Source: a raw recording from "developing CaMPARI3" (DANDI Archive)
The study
CaMPARI is a fluorescent calcium sensor that violet light converts permanently from green to red while calcium is high; it also dims reversibly on binding calcium. The authors expressed CaMPARI1 and candidate variants in mice with viral vectors and compared them by two-photon imaging of visual cortex.

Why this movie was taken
It is one of many recordings made for that comparison. It shows CaMPARI1, expressed by local AAV injection, in mouse C13 (P60), primary visual cortex, 130 µm deep by the recording's name; 950 nm excitation. Left: fluorescence, darker when calcium rises. Right: the same area, with each pixel's fall below its own 85th percentile, in noise units, shown white. The clip runs 0 to 39.73 s, 150 frames about 0.27 s apart, each averaging 8 raw frames and smoothed in time and space, so brief events are blurred. It is the end of a longer recording, placed using the authors' traces, not at random. Stimuli, and any violet light during the clip, are not recorded; no spatial scale. Motion and bleaching are uncorrected; mottle on the right is noise, and movement, bleaching, stray light or vessel shadows can also show there.

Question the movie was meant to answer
Does CaMPARI1 fluorescence change over time in this field, and if so where, when and how locally?

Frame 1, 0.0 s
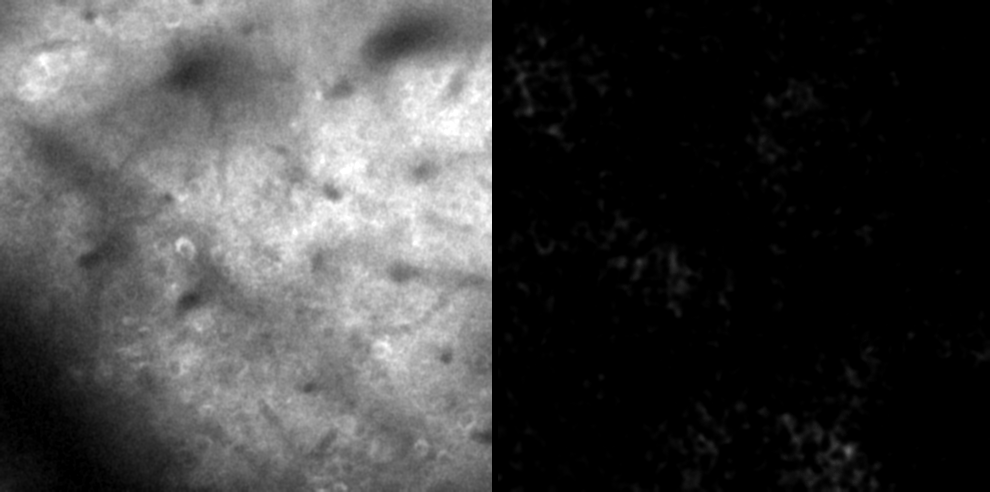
At 130 µm below the surface, probably upper layer 2/3 of visual cortex, neurons carrying the AAV make CaMPARI1 and fill their cytoplasm with it. The dense haze is mostly neuropil, the interwoven axons and dendrites of many cells. A few somata stand out as bright rings with darker centres, as expected if the sensor is sparse in the nucleus. Blood vessels carry no sensor, so they probably account for the dark spots and streaks, and the broad blurred shadows probably lie under larger surface vessels. The very dark corner could be another such shadow, the edge of the infected zone or uneven illumination.

When neurons fire, calcium enters through voltage-gated channels and, at active synapses, through NMDA receptors. CaMPARI1 binds it and dims, then recovers as pumps and exchangers clear the calcium. Photoconversion is a separate, permanent change needing violet light. The recording asks whether reversible dimming appears here, and whether single cells or shared neuropil produce it.

The tissue now looks close to its bright, low-calcium baseline: the dimming map is nearly black, with only faint, broken patches over neuropil and none clearly outlining a soma. Weak local activity could produce these, but so could noise or slight movement.

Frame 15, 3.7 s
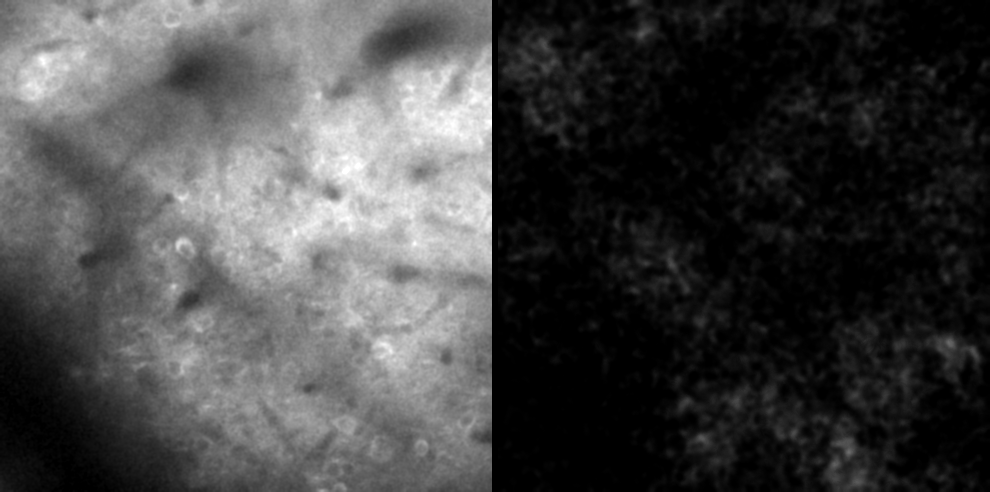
The neuropil has begun to dim across much of the field, as expected if calcium is rising together in many axons and dendrites. The dimming map first quietened until about 1.3 s. Faint patches then returned by 1.9 s, mainly in places already mottled at the start, and spread and merged, fastest between 3.2 and 3.7 s. They are strongest in the lower right neuropil, weaker in the upper left and centre, and nearly absent in the poorly labelled dark corner, where the signal is too weak to tell.

The patches are diffuse and wider than a soma, and none clearly outlines a ring. This favours shared input or a population up-state, probably with many weakly active processes, over a few strongly firing cells. In mouse visual cortex under other indicators, neuropil calcium rises coherently over at least 200 µm (PMC5519560).

The fall is still small, about 3% from the brightest moment. Labelled cell outlines keep their contrast, so a focus shift probably adds little, but changing blood volume could contribute. Recovery to baseline would favour calcium over bleaching, but would not exclude blood.

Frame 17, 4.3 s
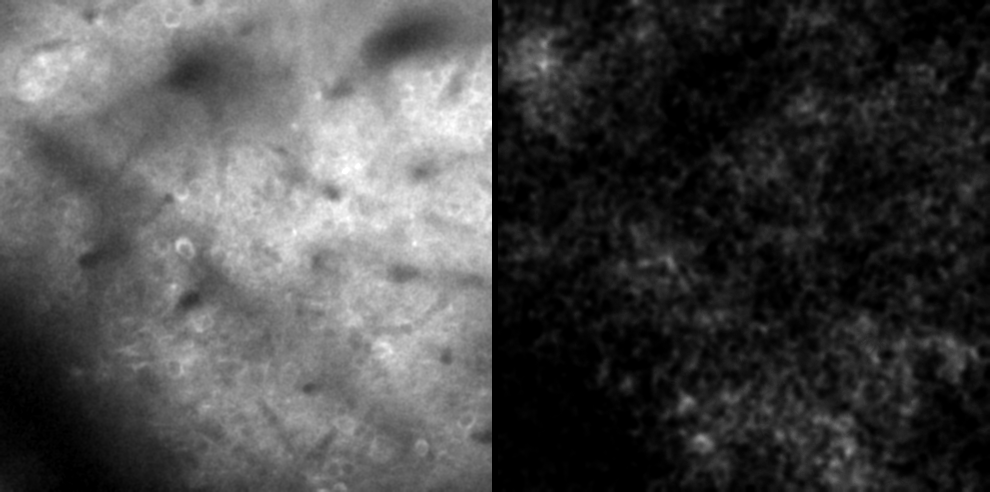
The neuropil dimming keeps spreading, consistent with calcium now rising in axons and dendrites across most of the labelled field. Tissue between the earlier patches, quiet at 3.7 s, fills with weak dimming through the centre and right, so the patches are less isolated. The upper-left patch strengthens too, while the brightest spot near the right edge stops growing and softens slightly, so the regions do not change in lockstep. Shared network input of uneven strength or timing would explain this.

A few compact spots, roughly soma-sized, now stand out in the lower neuropil, having been faint at 3.7 s. They could be individual neurons firing above the population, with calcium entering the cell body, but none yet forms a clear ring matching a labelled soma. A thin streak beside the bright central soma could be a dendrite or a movement edge. Some lower somata also look less distinct while other labelled rings keep their contrast, which fits dimming of those cells better than a focus shift. No recovery is visible yet.

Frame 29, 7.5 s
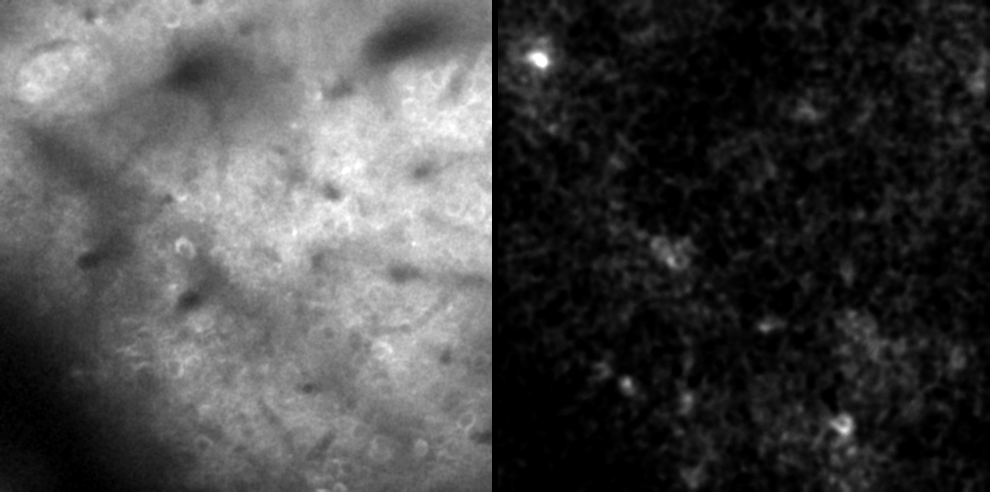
Calcium stays raised across the neuropil and is only slowly falling, while several compact structures, probably individual neurons, stand out more strongly. The diffuse dimming is broadest around 4.8 to 5.3 s, at about 4%, and is still about 3% at 7.5 s, strongest in the upper left and lower right. Such a plateau suggests that shared input continues, weaker or adapting, or that the slow calcium release of CaMPARI1 (PMC6202339) holds the signal up.

One lower structure becomes a small ring by 4.8 s and stays dimmed to 7.5 s. It overlies the ring-shaped labelled soma at lower right, which falls about 13% against 5% around it, making it the best single-cell candidate so far; a short tail beside it, gone by about 5.9 s, could be a proximal dendrite. The upper-left spot also strengthens, where a bright labelled structure disappears into its surroundings. A central cluster, over the two labelled rings left of centre, peaks near 6.4 to 6.9 s and begins to fade, and a lower spot seen at 4.3 s has largely recovered. Such staggered timing is hard to explain by one focus shift.

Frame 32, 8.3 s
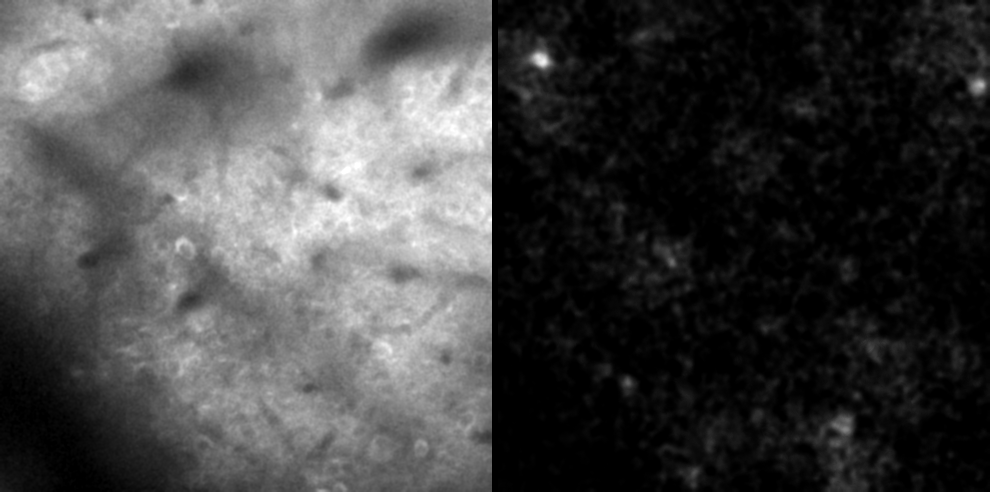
Calcium now begins to fall steeply in the neuropil and in most of the active cells together, while one new site probably becomes active. The shared dimming drops from about 3% at 7.5 s to 2% at 8.3 s, faster than during the preceding seconds, as expected if a common drive has stopped and pumps and exchangers are catching up. The lower ring-shaped cell recovers steadily and its rim blurs. The central cluster and the smaller lower spots fade alongside it, and the lower right neuropil patch thins.

Against this trend, a compact spot near the upper right margin, barely present at 7.5 s, appears by 7.7 s and is clear from 8.0 s, where fluorescence is about 11% below its baseline against 3% around it. It could be a neuron starting to fire; the tissue barely moves here, but no matching soma is evident. The upper-left spot weakens only slightly, so its calcium probably remains high. These opposite changes are hard to explain by bleaching or a uniform brightness shift, and point to cell-specific activity as the shared wave ends.

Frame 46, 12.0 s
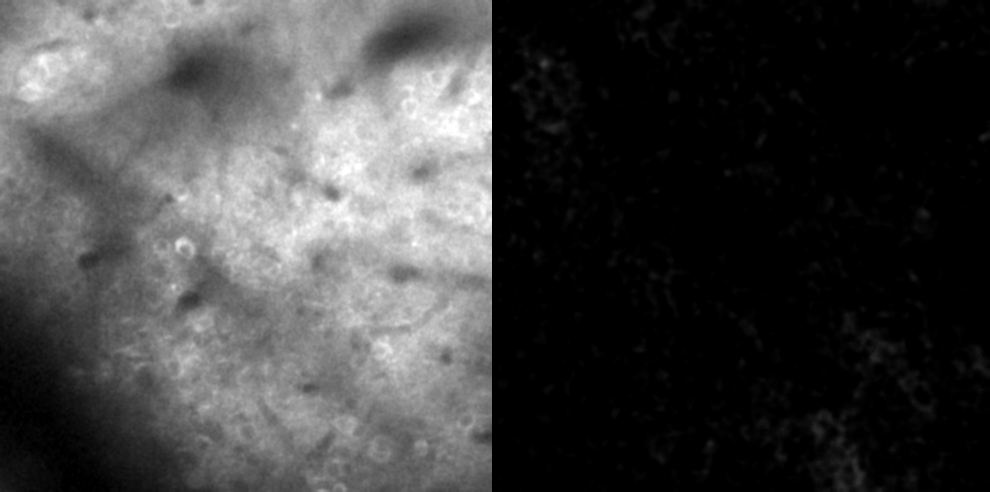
The population returns to low calcium, as expected when firing becomes sparse and pumps and exchangers catch up. The shared neuropil dimming collapses from about 2% to 0.7% by 9.1 s, then stays near that level until 11.7 s. That fast end to a wave lasting about 4.5 s suggests a common input switching off. The upper-left and right-margin spots fade with it, largely gone by 9.6 s, so the right-margin event lasted only about 2 s; a brief burst in one cell would fit. The central cluster fades more gradually.

Weak dimming lingers in the upper-left neuropil and the lower right, perhaps from continuing local input. One exception to the decline is a labelled soma in the bright cluster at lower right, which dims around 10.1 to 10.7 s by about 8%, against 2% around it, and recovers by 12.0 s. This was probably a short burst in one cell outside the shared wave.

The ring-shaped soma that had dimmed at lower right is clearer again, consistent with its sensor regaining brightness. Other labelled outlines keep the same contrast, so refocusing is unlikely to explain it.

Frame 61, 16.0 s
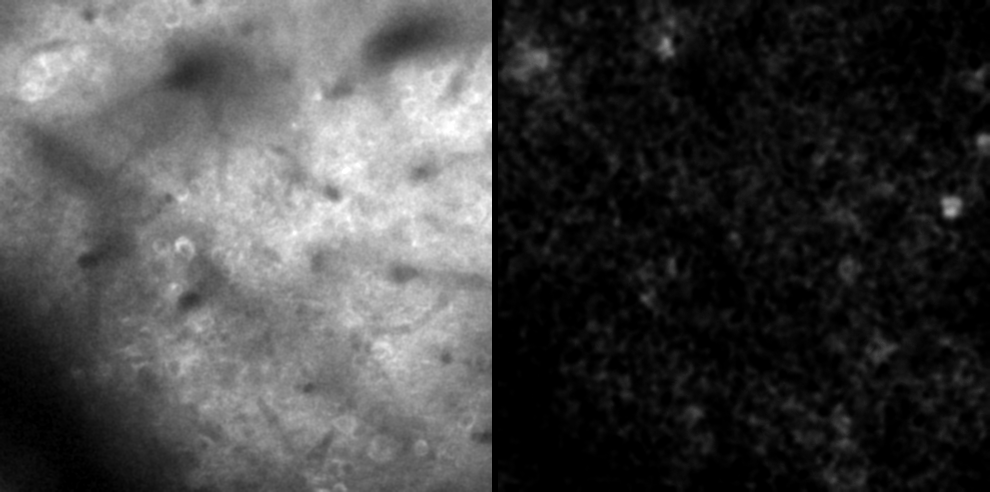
Calcium is rising again across the population after a lull, with a few cells leading. The neuropil is quietest near 12.8 s, back at its starting brightness, which supports reversible dimming. A slight, diffuse rise at 13.9 s subsides by 14.7 s. A site on the right margin dims with it from 13.3 s, weakens, then returns by 15.7 s. It lies several cell widths from the margin site active at 8 s, so it is probably a different cell.

A compact, soma-sized site in the right-hand neuropil then begins to dim by 15.5 s and strengthens sharply by 16.0 s, to about 11% against 3% around it, fitting a neuron firing a burst that opens its voltage-gated calcium channels. It overlies a faint labelled ring whose rim darkens, so a soma is likely. Spots also strengthen near the top, from about 15.2 s, and at the upper-left labelled structure.

Between 15.5 and 16.0 s, weak dimming also spreads across nearly the whole labelled field. Shared synaptic input could cause this, but it is more even than the earlier patchy episode, so a brightness change or blood volume could contribute. The compact sites stand well above it, making local calcium entry more convincing there.

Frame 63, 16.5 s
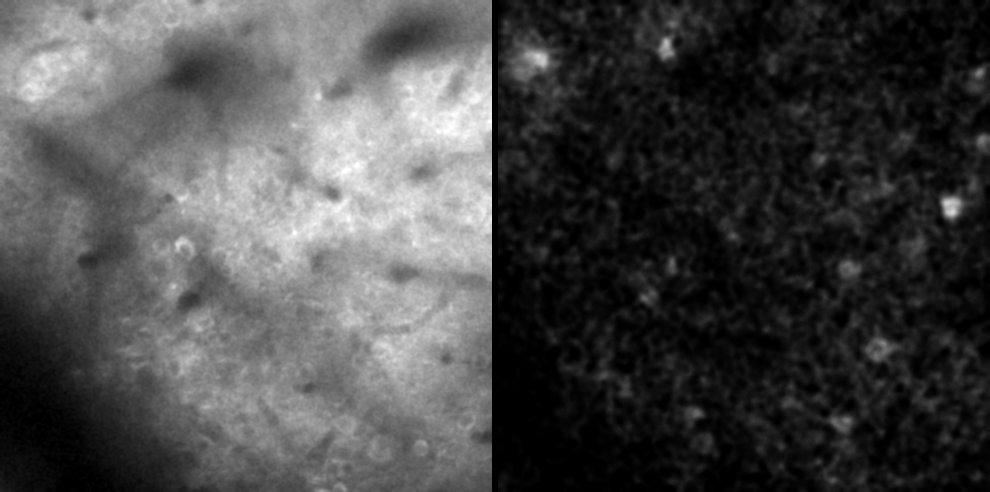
Calcium appears to keep rising in several individual neurons at once, so the recruitment begun by the right-hand cell now looks like a population event. That site dims slightly further, more slowly than before 16.0 s, while the upper-left and top spots strengthen steadily. In the lower right, a small ring of dimming sharpens where a labelled ring-shaped soma in the bright cluster becomes less distinct, and the separate lower right soma of the first wave dims again too. Ring against ring is what cytoplasmic sensor around a sensor-poor nucleus should give, making these strong single-cell candidates. Another soma-sized ring above the cluster partly fills in, and a lower spot also lies close to a labelled ring.

Dimming reaches about 3.5% across nearly the whole labelled field too. Shared synaptic input driving both neuropil and somata would explain this, with cells firing at different strengths: the strongest sites fall by 10% or more. The background change is rather even, so a brightness or blood-volume change could add to it, but labelled cells that are not dimming keep their outlines, which leaves little room for a focus shift.

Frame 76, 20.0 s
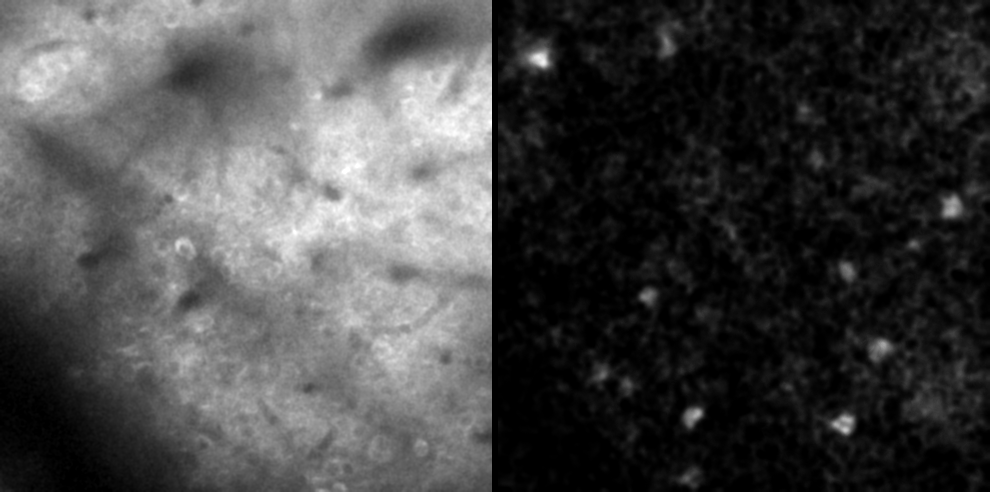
Calcium stays high across the population for about three seconds, and a scattered set of probable neurons dims further on top of it. The widespread dimming holds near 3.5 to 3.8% from 16.8 to 19.5 s and only then starts to fall, still near 3% at 20.0 s. Over the same time the lower sites and one left of centre strengthen into compact, soma-sized spots. Continuing shared input, with calcium building up in the more active cells, would explain this. The separate growth argues against a uniform brightness change as their cause.

The cells are not in step. The right-hand site holds until 19.5 s, then weakens; the top spot declines slightly earlier; a small neighbour of the right-hand cell peaks near 17.6 s and fades; and a lower-left pair emerges later. Several seconds of dimming could mean repeated firing, but CaMPARI1 releases calcium slowly, with a half-time near 2.4 s as purified protein (PMC6202339), so it may outlast the spikes.

The upper-left site sits on a bright, tapering labelled structure that is lost while it dims, perhaps a small soma with a process. A faint central streak from 18.9 s could be a dendrite or a movement edge. Weak patches at the upper and lower right suggest local input persists.

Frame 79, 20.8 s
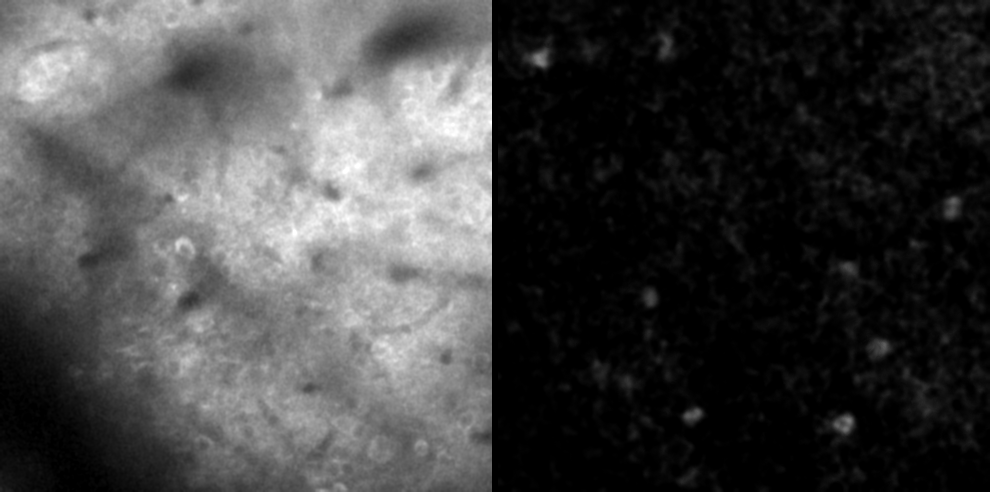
The neuropil and most of the active cells now recover together, as expected if a shared drive has stopped and pumps and exchangers are lowering cytoplasmic calcium. The widespread dimming falls from about 3% to 1.6% in less than a second, as quickly as the first wave ended. Compact dimming weakens steadily from 20.0 to 20.8 s at the upper-left, right-margin, right-hand, lower and left-of-centre sites, the lower-left pair becomes barely distinct, and the spot at the bottom edge roughly halves. No new site appears. This shared decline contrasts with the staggered recruitment before: the end of a common input could cause it, or the sensor's slow calcium release could set a similar pace in each cell.

The lower right site fades least and now resolves into a small ring with a dark centre over its labelled soma, which supports cytoplasm still calcium-loaded around a sensor-poor nucleus. Weak neuropil patches remain at the upper and lower right. Because everything falls at once, a slight overall brightening could add to the recovery, but the compact sites lose more signal than their surroundings.

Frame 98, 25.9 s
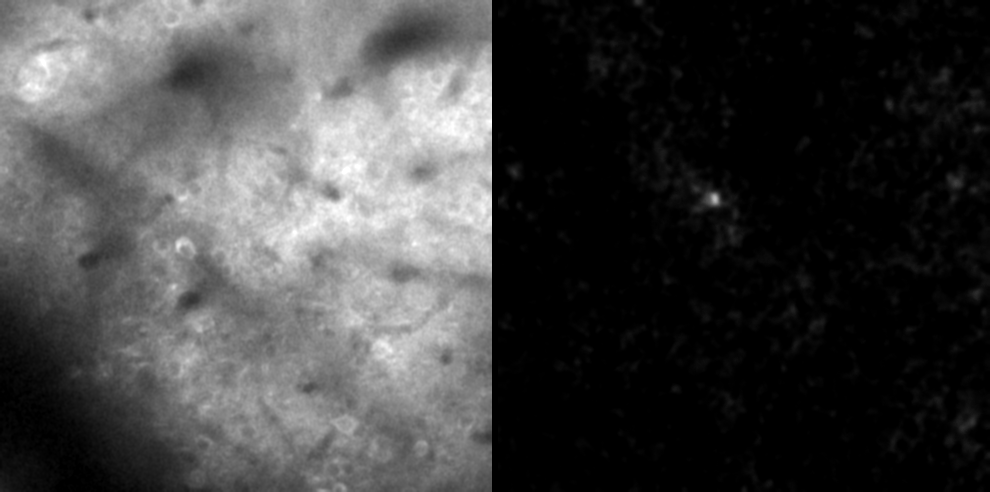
Most neurons have returned to low calcium, and activity is now down to isolated cells. The earlier sites fade fastest by 21.6 s and are mostly gone by 22.4 s, the upper-left one last. Where the lower right cell showed a ring of dimming, its labelled ring-shaped soma is now distinct, while other labelled outlines have not sharpened. This reversal at the same place is strong evidence for reversible calcium binding in a cell body.

While the others recover, a cell near the lower right margin starts dimming between 21.6 and 22.4 s, peaks near 23 s at about 12% against 2% around it, and is mostly recovered by 25.9 s. The ring of dimming overlies a clearly labelled ring-shaped soma that fades and then returns, so this is another convincing single cell, active when the population is quiet. A brief burst would fit, with pumps, exchangers and slow calcium release by the sensor shaping the roughly two-second decline. Only a slight neuropil rise accompanies it.

The neuropil is quietest around 24.3 to 25.1 s, with a weak central patch persisting. By 25.9 s a spot smaller than the ringed somata appears within it, perhaps part of a soma or a dendrite, as faint dimming returns elsewhere. This could mark new network input.

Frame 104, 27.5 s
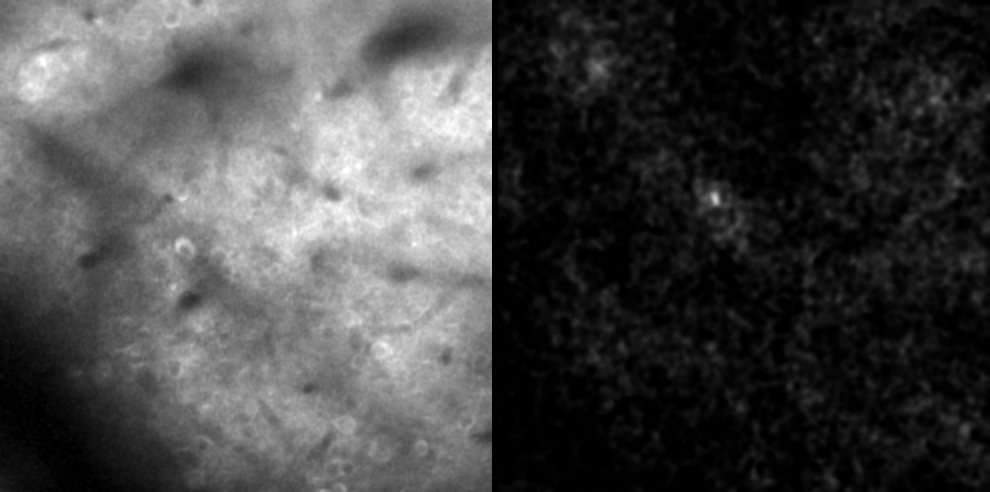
Calcium is probably rising again across the neuropil as local activity at the small central site begins to wane. That spot strengthens until about 26.4 to 26.7 s, to about 12% against 3% around it, then stands out less by 27.5 s, partly because the diffuse dimming beside it keeps growing. A short burst in part of a soma or a dendrite, embedded in neuropil receiving input, would fit, but no labelled ring identifies the cell. A smaller spot near the right margin also peaks around 26.4 to 26.7 s and then blends into its surroundings.

The upper-left patch emerges from 26.1 s, beside the compact upper-left site of the earlier waves rather than on it. From 26.9 s weak dimming spreads through most of the labelled field, strongest in the upper-right and upper-left neuropil. This return of the faint dimming seen at 25.9 s suggests a new wave of shared synaptic input, still without the strong, soma-like recruitment seen at 16.5 s. Labelled outlines lose only about 1% of their contrast, so a focus shift could contribute little to the widespread part.

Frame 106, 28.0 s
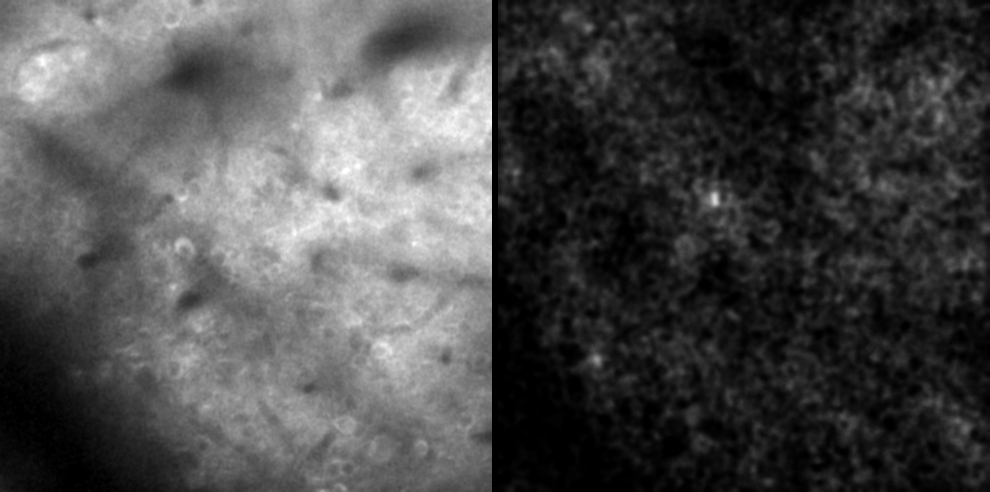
Calcium keeps rising across the neuropil, and the first compact sites are now joining this wave. Weak dimming grows by 27.7 s, then faster by 28.0 s, and spreads through most of the labelled tissue. It is strongest in the upper-right neuropil, where it was already developing, as expected if shared synaptic input is raising calcium in many axons and dendrites to different degrees.

A lower-left site emerges by 27.7 s and is distinct by 28.0 s. It lies beside the pair active around 20 s, roughly a cell width from the nearer one, so it is more likely a neighbour than a repeat. The central spot holds rather than continuing to fade, through either continued firing or slow calcium release by the sensor.

Below the central spot, faint soma-sized dimming begins over the bright labelled soma left of centre, which is already about 5% below its surroundings by 28.0 s. This is early but probably marks calcium entering that cell. The rapid, rather even background rise could also include a brightness or blood-volume change; later recovery would exclude only bleaching.

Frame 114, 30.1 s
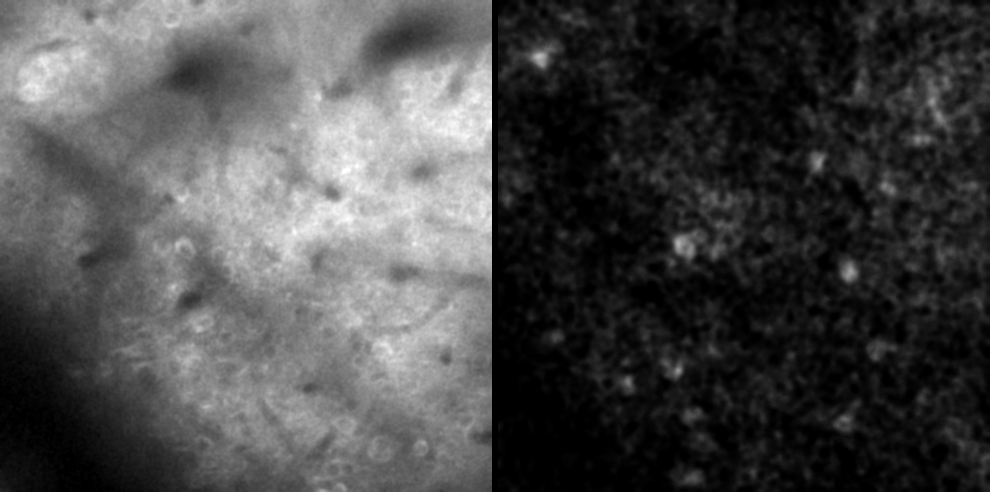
Calcium now seems concentrated in several individual neurons while the shared neuropil rise starts to subside, much as late in the 16 s wave. Diffuse dimming peaks near 5% at 28.5 s and is lower, about 3.6%, by 30.1 s, although upper-right neuropil remains patchy. The small central spot fades into its surroundings by 29.9 s.

The faint dimming below that spot strengthens by 28.8 s into a ring that overlies the bright labelled soma left of centre, which falls about 14% against 5% around it. That match makes calcium entry into this cell's cytoplasm likely, probably during spiking; it had not dimmed clearly in the 16 s wave. The upper-left site and two probable cells right of centre also return from 28.8 s and persist, so these cells are probably recruited repeatedly. The strong right-hand cell of the 16 s wave stays silent, so each wave draws on an overlapping but different set of neurons. Weaker dimming reappears at the lower right labelled soma.

Recruitment is staggered: the new lower-left site fades as one of the earlier pair peaks near 29.1 to 29.3 s, and another emerges by 29.9 s. Opposite changes amid a falling background fit cell-specific firing better than a uniform brightness change.

